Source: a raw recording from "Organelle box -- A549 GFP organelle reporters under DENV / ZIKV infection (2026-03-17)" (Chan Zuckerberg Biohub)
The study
Live A549 human lung adenocarcinoma cells, each well carrying one GFP-tagged organelle marker, were imaged in 3D every 6 h on a spinning-disk confocal, in two uninfected wells, one Dengue-infected well and one Zika-infected well. For this marker there are 18 uninfected, 9 Dengue and 8 Zika fields. Fields of one well may overlap and are not independent replicates.

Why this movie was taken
It is one field of uninfected control well B1, part of a routine collection and not picked for any event. Left: GFP-tagged NPM1, a nucleolus marker, as a maximum projection that may not span the cells' whole depth, shown with gamma 0.7 and fixed contrast; the brightest parts can saturate. Right: label-free phase reconstructed from brightfield, one plane. Scale 0.353 µm per pixel. There are only 5 frames, at 0, 6, 12, 18 and 24 h after the first frame, so cells can move, divide or detach unseen between frames. No virus was added here; in infected wells filming began a few hours after virus addition. Bleaching, drift and focus were not corrected.
Question the movie can be asked: in uninfected cells, what do the NPM1 signal and the cells' number, shape and position do over 24 h, as a baseline for the infected wells?

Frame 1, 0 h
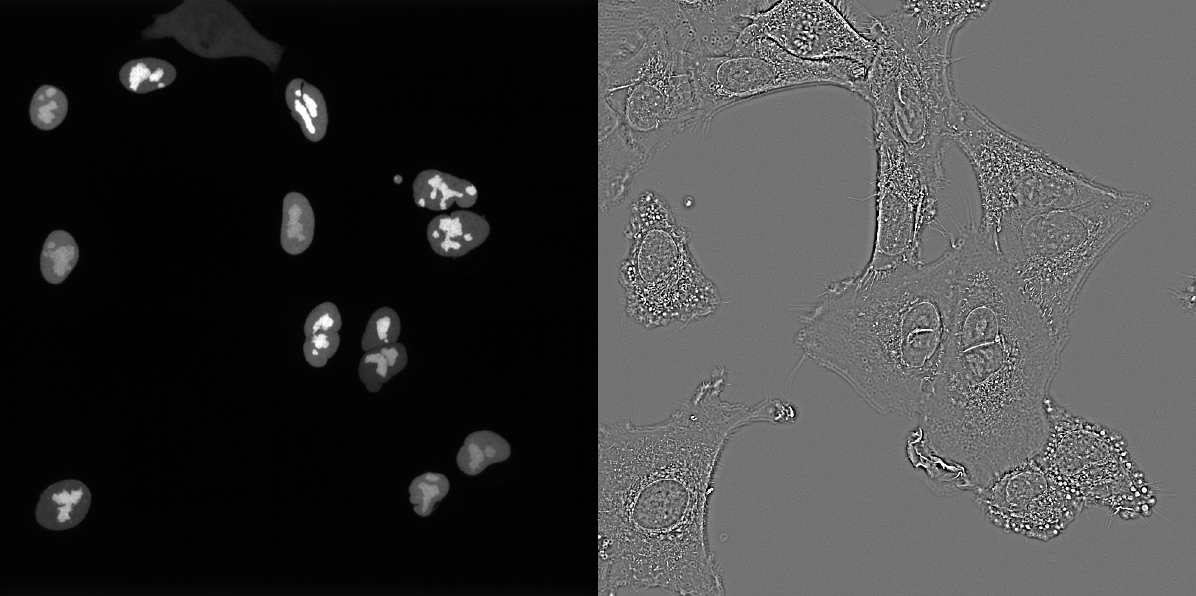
NPM1 is an abundant nucleolar protein that helps form the granular outer layer, where ribosomal subunits mature. It also exchanges with a pool in the nucleoplasm, so GFP-NPM1 reports both nucleolar shape and how the protein is partitioned. From other work, it spreads through the cell when nucleoli disassemble in mitosis, and nucleolar stress can shift it into the nucleoplasm (PMC5133708). This uninfected field asks how much these features, and the cells' number, shape and position, change over 24 h without virus.

At the start, about a dozen nuclei hold NPM1 in irregular, often branched nucleoli above a dimmer nucleoplasm, as expected of interphase cells making ribosomes. Brightness and nucleolus-to-nucleoplasm contrast differ greatly between neighbours, probably through unequal tag expression, so the baseline is already heterogeneous. One cell at the top edge is instead probably in early mitosis, between prometaphase and metaphase: NPM1 fills its whole body evenly apart from small dark patches, which lie where phase shows a cluster of dense, chromosome-like bodies and no nuclear outline. It is still spread, so dispersal of NPM1 need not come with full rounding. Some nuclei are lobed or tightly paired, and a small NPM1-positive body near one pair is probably a micronucleus, consistent with imperfect division in this cancer line. The cells are adherent and subconfluent, some broad and flat, others compact and rich in granules or vesicles, with open substrate for migration.

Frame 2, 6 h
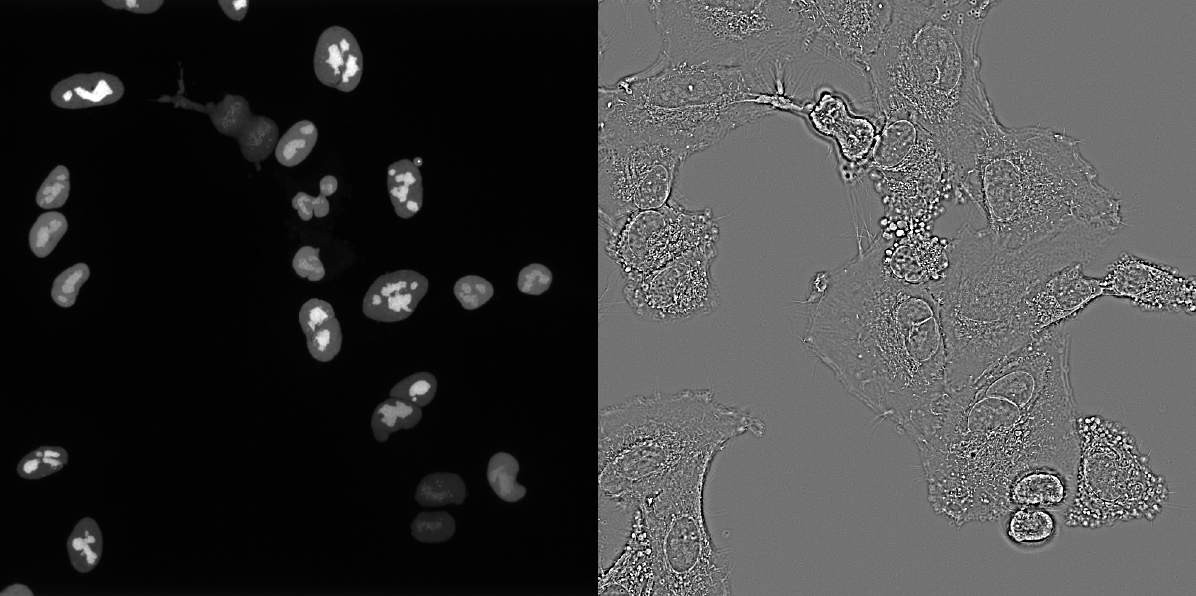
Mitosis now disperses NPM1 in this untreated population. Near the top, a rounded, dumbbell-shaped cell is in late anaphase or telophase: NPM1 fills both halves dimly, with brighter fine texture over each presumed chromosome mass. From other work, NPM1 is phosphorylated in mitosis and joins the layer coating chromosomes (PMC4032110), so this fits reversible disassembly. Lower down, two small rounded partners have already separated; NPM1 gathers there as fine foci over each chromosome mass, before true nucleoli return. One of the compact cells there at 0 h is the likely parent.

Two granular central cells with blebbed edges are probably recent daughters too. Their nuclei are small, lobed and weak in nucleolar contrast, a faint NPM1 pool remains in their cytoplasm, and their summed signal is close to that of a single weak-contrast nucleus that lay nearby at 0 h. Faulty division, squeezing or stress could also deform them, so such nuclei occur without virus.

Nuclei rise to over twenty, through division and probably entry from outside. The tightly paired nuclei at right have probably moved apart in separate cells, one keeping its micronucleus, which holds an NPM1 focus. Two lower nuclear pairs stay together, consistent with binucleate or lobed cells.

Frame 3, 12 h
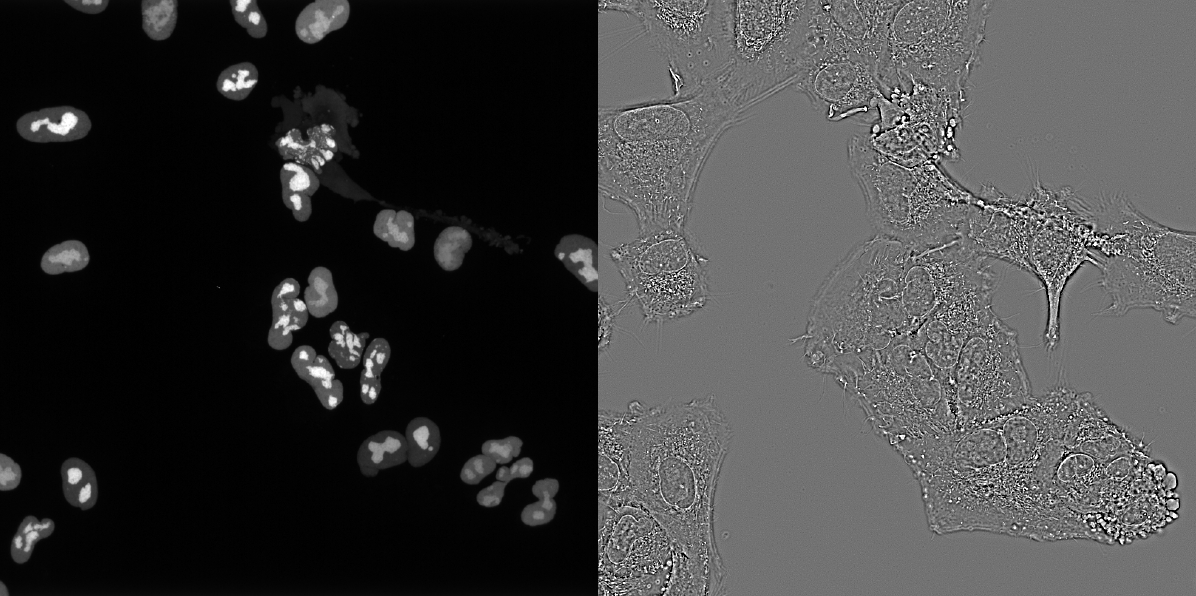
The mitotic cells of 6 h have left mitosis: no rounded cell remains, and NPM1 is again concentrated in nucleoli wherever it is bright. Two adjacent nuclei in the central island carry many small, separate nucleoli plus scattered foci. In other human cells, newly formed nucleoli start small and numerous and later fuse (PMC6879204), so these may be recent daughters. Their dim nucleoplasm and strong nucleoli best match the two large, brightly labelled nuclei that lay above and to the right at 6 h and are no longer there, but six hours is too long to trace lineage.

Near the upper division site, a clustered, heavily lobed nucleus holds bright nucleoli and many scattered foci, while dim NPM1 fills adjoining cytoplasm and a long, beaded process. It may descend from that division, with NPM1 re-import still incomplete; a leaky nuclear envelope or excess tag could also explain the pool. The dim signal has more than one level, stronger in a blebbed flap beyond the nucleus, so two cells may overlap here in projection. Dispersed signal alone is therefore a poor sign of mitosis.

The binucleate-looking pair, one nucleus with a compact nucleolus and one with a branched nucleolus, keeps its pattern while shifting together. Beside it, where the two rounded partners divided, a cluster of small nuclear lobes lies among vesicle-rich, spread cytoplasm. These lobes are probably those daughters' nuclei, re-formed in pieces, since their label resembles that of the compact parent. Nuclear number rises to the mid-twenties as cells migrate and crowd centrally.

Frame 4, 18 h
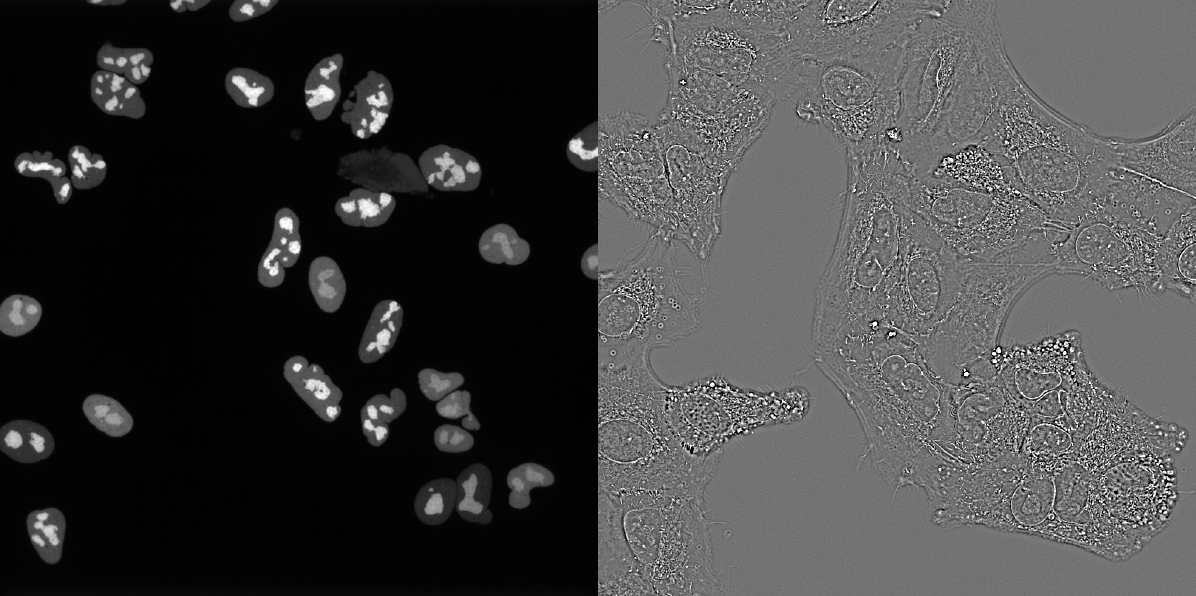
The interphase population keeps growing and joining up, now with about thirty nuclear bodies, while no cell is rounded for mitosis. Divisions between frames or entry from outside could account for the new nuclei at upper left. Cells bridge the upper gap as broad sheets, and their smooth, concave free edges suggest actomyosin tension between adhesions.

A dim NPM1 pool now fills a compact, granule-rich body with no visible nucleoli, beside ordinary nuclei. Its centre is about half as bright as its smooth end and coincides with packed granules, which may exclude the protein; a nucleus that has failed to import NPM1 is possible, but none is outlined. It may be the blebbed flap of 12 h, now separate from the lobed nucleus. This could be an enucleate fragment or an abnormal or dying cell. The lobed nucleus may be the one above, which now has small side blebs.

In the central island, nuclei carry fewer, larger nucleoli where many small ones lay at 12 h. Two of them have the same nucleoplasmic NPM1 level as that earlier pair and a larger nuclear total, consistent with postmitotic fusion and growth, though identities are uncertain. The binucleate-looking pair again moves together, nearly 30 µm since 12 h, strengthening the binucleate reading; the nuclear cluster in the vesicle-rich cells persists without rounding.

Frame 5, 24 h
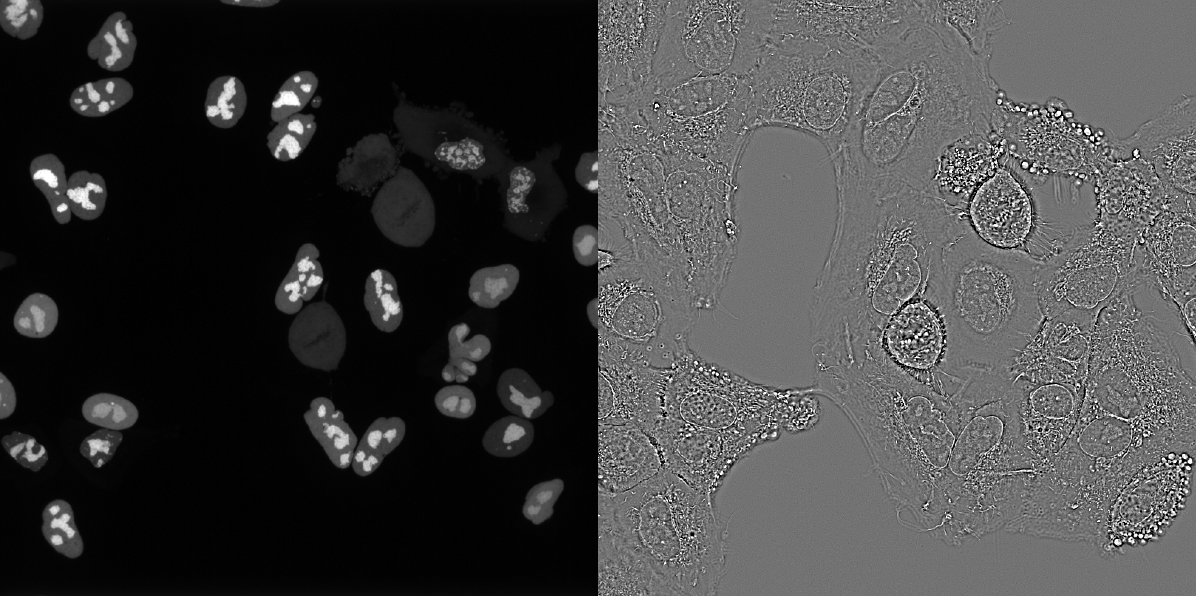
The uninfected cells now show the mitotic NPM1 cycle at two stages. Two rounded central cells with retraction fibres are in metaphase: NPM1 is nearly uniform through each cell, except for a darker bar, the chromosome plate seen edge-on. The lower one probably came from the nucleus with weak nucleolar contrast lying there at 18 h, which is now missing. Their dimness fits nucleolar NPM1 diluted through the whole cell and need not mean loss.

To the upper right, two adjoining cells with blebbed edges are probably new daughters: their small nuclei hold many NPM1 foci, while some protein remains cytoplasmic. This fits nucleolar reassembly and nuclear re-import under way. A pair at lower left, with denser nucleoli and faint cytoplasmic signal, may be slightly older daughters of a nucleus seen there at 18 h.

The granular body still lacks a visible nucleus or nucleoli, favouring a fragment or abnormal cell over mitosis. The blebbed nucleus of 18 h probably now lies against its neighbour, with a small separate NPM1-positive body beside them holding two tiny foci; it may be a bleb that detached as a micronucleus. Elsewhere interphase nucleoli persist, including in a strongly lobed nucleus. Uninfected baselines therefore include transient NPM1 dispersal, cell rounding and blebbing.

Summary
NPM1 concentrates in interphase nucleoli, where ribosomal subunits mature, and exchanges with the nucleoplasm. From other work, mitosis disassembles nucleoli and releases NPM1, which re-enters daughter nuclei and gathers into new nucleoli that fuse (PMC4032110, PMC6879204). The frames sample parts of this cycle. At 0 h, about a dozen nuclei held irregular nucleoli of widely varying brightness, and one still-spread cell, with NPM1 throughout and chromosome-like gaps, was probably in early mitosis. At 6 h, a dumbbell-shaped cell was in late anaphase or telophase, two rounded partners were finishing division, and two granular, blebbed cells with small lobed nuclei were probably recent daughters. At 12 and 18 h no cell was rounded, but a cluster of nuclear lobes lay where the partners had divided. Two central nuclei carried many small nucleoli at 12 h, and nuclei there with the same nucleoplasmic level had fewer, larger ones at 18 h, which fits fusion if they are the same nuclei. At 24 h, two rounded cells showed metaphase plates as bars excluding NPM1, and two pairs of probable daughters were rebuilding nucleoli while some NPM1 remained cytoplasmic. Meanwhile the adherent cells migrated and joined into broader sheets, and nuclear bodies rose to about thirty.

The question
Partly answered. In every frame most nuclei keep NPM1 in nucleoli above a dimmer nucleoplasm, with no population-wide loss or dispersal. Nuclear bodies rise from about a dozen (0 h) to over twenty (6–12 h) and about thirty (18–24 h), through division and probably entry from outside. Cells remain mostly spread but move, crowd and bridge gaps; rounding appears at 6 and 24 h, and mitotic dispersal of NPM1 probably at 0 h as well. The six-hour gaps prevent reliable lineages, division rates or death counts, and lobed nuclei make nuclear number an imperfect cell count. Few nuclear points saturate (about 1% or less), but bleaching is uncorrected and a maximum projection under-reports protein spread through a thick rounded cell. One traceable nuclear pair lost about a fifth of its projected signal over 24 h, so small brightness trends are uncertain. Another field of this well and one of the other uninfected well also gain nuclei and show mitotic and post-mitotic cytoplasmic NPM1, so these features belong to the baseline. These few fields cannot define the wells' variation or show a viral effect.

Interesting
1. A granular body with dim NPM1, a darker centre and no visible nucleus persists at 18–24 h, and may already be the blebbed flap of 12 h. It may be a cytoplast or a dying cell, perhaps left by an abnormal division. It need not continue the dim cells of 0 and 6 h, which show chromosome-like gaps or NPM1-textured chromosome masses typical of mitosis. Confidence is moderate that it is abnormal and low for its history. DNA, membrane and viability dyes with ten-minute imaging would test this.

2. A paired nucleus, one with a compact nucleolus and one with a branched nucleolus, stays together from 0 to 24 h while moving about 15–36 µm in each interval, without visible mitosis. It could be a binucleate cell after failed cytokinesis, perhaps arrested. Its total signal does not grow, but bleaching could hide growth. Confidence is moderate for binucleation and low for arrest. A membrane label, a FUCCI reporter and p21 staining would test it.

3. A probable micronucleus contains an NPM1 focus at 0 and 6 h, and a similar body with two tiny foci lies beside other nuclei at 24 h. Either may have captured a chromosome carrying ribosomal DNA, or simply imported NPM1. Confidence is low. DNA staining, rDNA FISH and nascent-RNA labelling would distinguish these.

